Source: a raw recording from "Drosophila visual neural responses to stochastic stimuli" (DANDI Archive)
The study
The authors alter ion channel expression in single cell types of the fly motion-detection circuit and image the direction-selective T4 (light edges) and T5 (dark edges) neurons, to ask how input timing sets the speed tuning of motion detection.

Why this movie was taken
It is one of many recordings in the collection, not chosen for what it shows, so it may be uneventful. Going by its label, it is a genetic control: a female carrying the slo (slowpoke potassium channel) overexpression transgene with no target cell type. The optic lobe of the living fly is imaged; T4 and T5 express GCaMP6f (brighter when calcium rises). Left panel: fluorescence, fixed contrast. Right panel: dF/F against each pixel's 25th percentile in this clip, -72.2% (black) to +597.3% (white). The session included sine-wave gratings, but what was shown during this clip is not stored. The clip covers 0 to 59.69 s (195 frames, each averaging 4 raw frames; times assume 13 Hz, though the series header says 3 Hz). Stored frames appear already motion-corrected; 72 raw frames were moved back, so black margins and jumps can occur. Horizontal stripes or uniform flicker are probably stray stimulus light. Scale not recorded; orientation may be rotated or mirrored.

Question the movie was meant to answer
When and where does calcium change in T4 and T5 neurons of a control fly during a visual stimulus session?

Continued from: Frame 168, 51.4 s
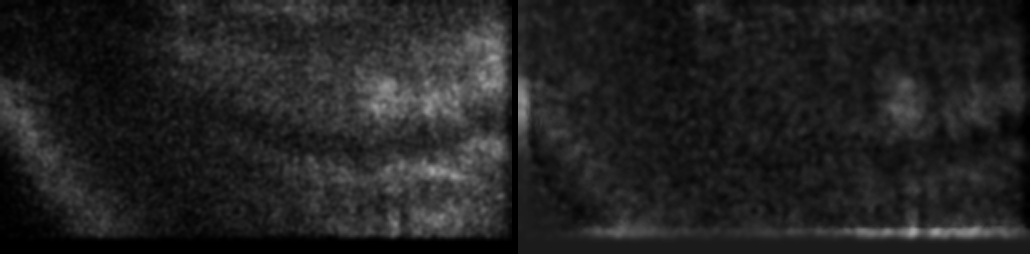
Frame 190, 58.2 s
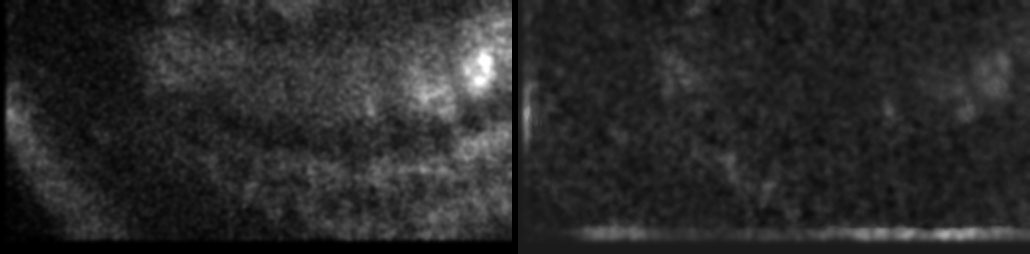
T4 or T5 groups in the cluster start a calcium rise as the stray background light climbs again, while one small set of neurites ends a long active spell of its own. The outermost cluster group rises from 57.8 s and holds two intense spots at 58.2 s; its neighbour is following more weakly, and dF/F is moderate because resting label is dense. A weak patch at the other end of the same band and an oblique streak through the thinner lower band rise at the same time. The curved edge has moved little, so displacement cannot explain this. Several separate sites answering together recall the onset at 8.0 s, again as the screen apparently begins to brighten, so T4 is the likelier source.

The small branched group peaks near 51.7 to 52.3 s, falls to about half by 53.5 s, stays there until about 55.5 s, climbs again until 57.2 s and is a faint spot by 58.2 s. It keeps its place and never returned to rest, so it is probably the same neurites active for some eight seconds rather than one drifting through focus. The background light was steady for most of that time, so this activity looks independent of moving edges.

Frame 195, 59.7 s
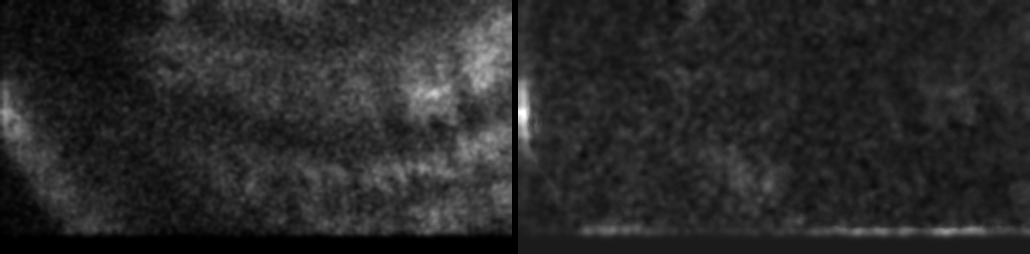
Both T4 or T5 groups in the densely labelled cluster hold high calcium together, then clear as the clip ends. The outermost group reaches its plateau by about 58.2 to 58.5 s, and its neighbour, which started later, gains and broadens until 58.8 to 59.1 s. They overlap for most of a second rather than exchanging activity, and both drop sharply at 59.4 s. The tissue barely moves, so calcium clearance is the main cause, perhaps with some blurring. The outer group's lead matches the order at 33 to 34 s, when activity went on to travel toward the curved edge, and is the reverse of 24 to 25 s, when the neighbour rose strongly first.

The patch in the thinner lower band persists and is strongest at 59.7 s, so not all columns are returning to rest. The lower band's facing edge near the cluster never brightens. No front crosses the bands before the recording stops. The stray background light has risen but is not yet as high as in earlier bright periods, so an edge may still be on its way.

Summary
T4 and T5 compare signals from neighbouring points in visual space. From other work, T4 answers light edges and T5 dark edges, and their axons end in four lobula plate layers, one per preferred direction (PMC5582866). In this control, GCaMP6f reports mostly resting calcium, interrupted by grouped local rises and three travelling waves.

The cluster rose briefly at 0.3 s. From 7.7 s a two-lobed body, the outer cluster group and patches in both bands rose together and declined over about three seconds. A front then ran along the lower band from the curved edge toward the cluster (11.4 to 12.6 s). A second went the same way at 23.7 to 25.5 s, reaching the cluster and, by 26.2 s, the lower band's facing edge. A third ran the opposite way through both bands at 34.2 to 35.7 s, after the outer cluster rose at 33 to 34 s. One small group above the gap stayed active from about 49.5 to 57.5 s. The cluster and thinner lower band rose from 57.8 s. Tissue shifts, strongest in the first six seconds and near 23.7, 34.8 and 48.6 s, mimicked other activity.

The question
The movie answers when and where fairly well. The best-supported responses are the three fronts, because they remain after allowing for tissue movement and cross columns in order. They are very probably visual: four other flies in this collection show a front near 12 s, with activity again near 24, 34 to 35 and 46 to 48 s, and the clearest of them shows the same directions.

The stimulus was not stored, but the stray background light rises at about 8 to 12, 33 to 35.5 and from 57.5 s, and falls at 20 to 26 and 45 to 49 s. Light edges and dark edges alternately filling the screen would do this, so the fronts at 12 and 35 s are probably mainly T4 and the one at 24 s mainly T5. Silence while the background stays high or low (13 to 22, 28 to 32 and 37 to 42 s) shows that motion, not steady brightness, drives these cells, in keeping with weak T4/T5 responses to full-field flashes in other controls (PMC13211874).

The movie cannot assign layers or show preferred directions or speed tuning, and one fly cannot show that this control is normal. The curved edge's rim and the line at the cropped border are displacement and margin effects.

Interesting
First, the direction of travel reverses. The neighbouring cluster group rose strongly before the outer one at 24.9 to 25.2 s, but the outer led at 33 to 34 and 58 s. My confidence in the reversal is high; that it reflects edges moving in opposite directions is likely but unproven. Stimulus timing would settle it, and would show whether different layers carry the two directions.

Second, the fronts cleared within about half a second, but the two-lobed body and its companions took about three. Continued drive by the slowly brightening screen or slow calcium clearance could explain this. My confidence is moderate, because focus changed at onset. The quick clearance suits the 13 Hz time base better than 3 Hz, given how fast GCaMP6f usually lets go of calcium.

Third, the small group above the gap was active for about eight seconds while the background light was mostly steady, in the same place throughout. The weak spot at 43.7 s was elsewhere. Spontaneous activity in a few neurites is my best guess, with moderate confidence. Recording in darkness would test it. It is also notable that other flies showed a front at 46 to 48 s, whereas this one had only a brief spot at 45.5 s; displacement and blur may have hidden it.

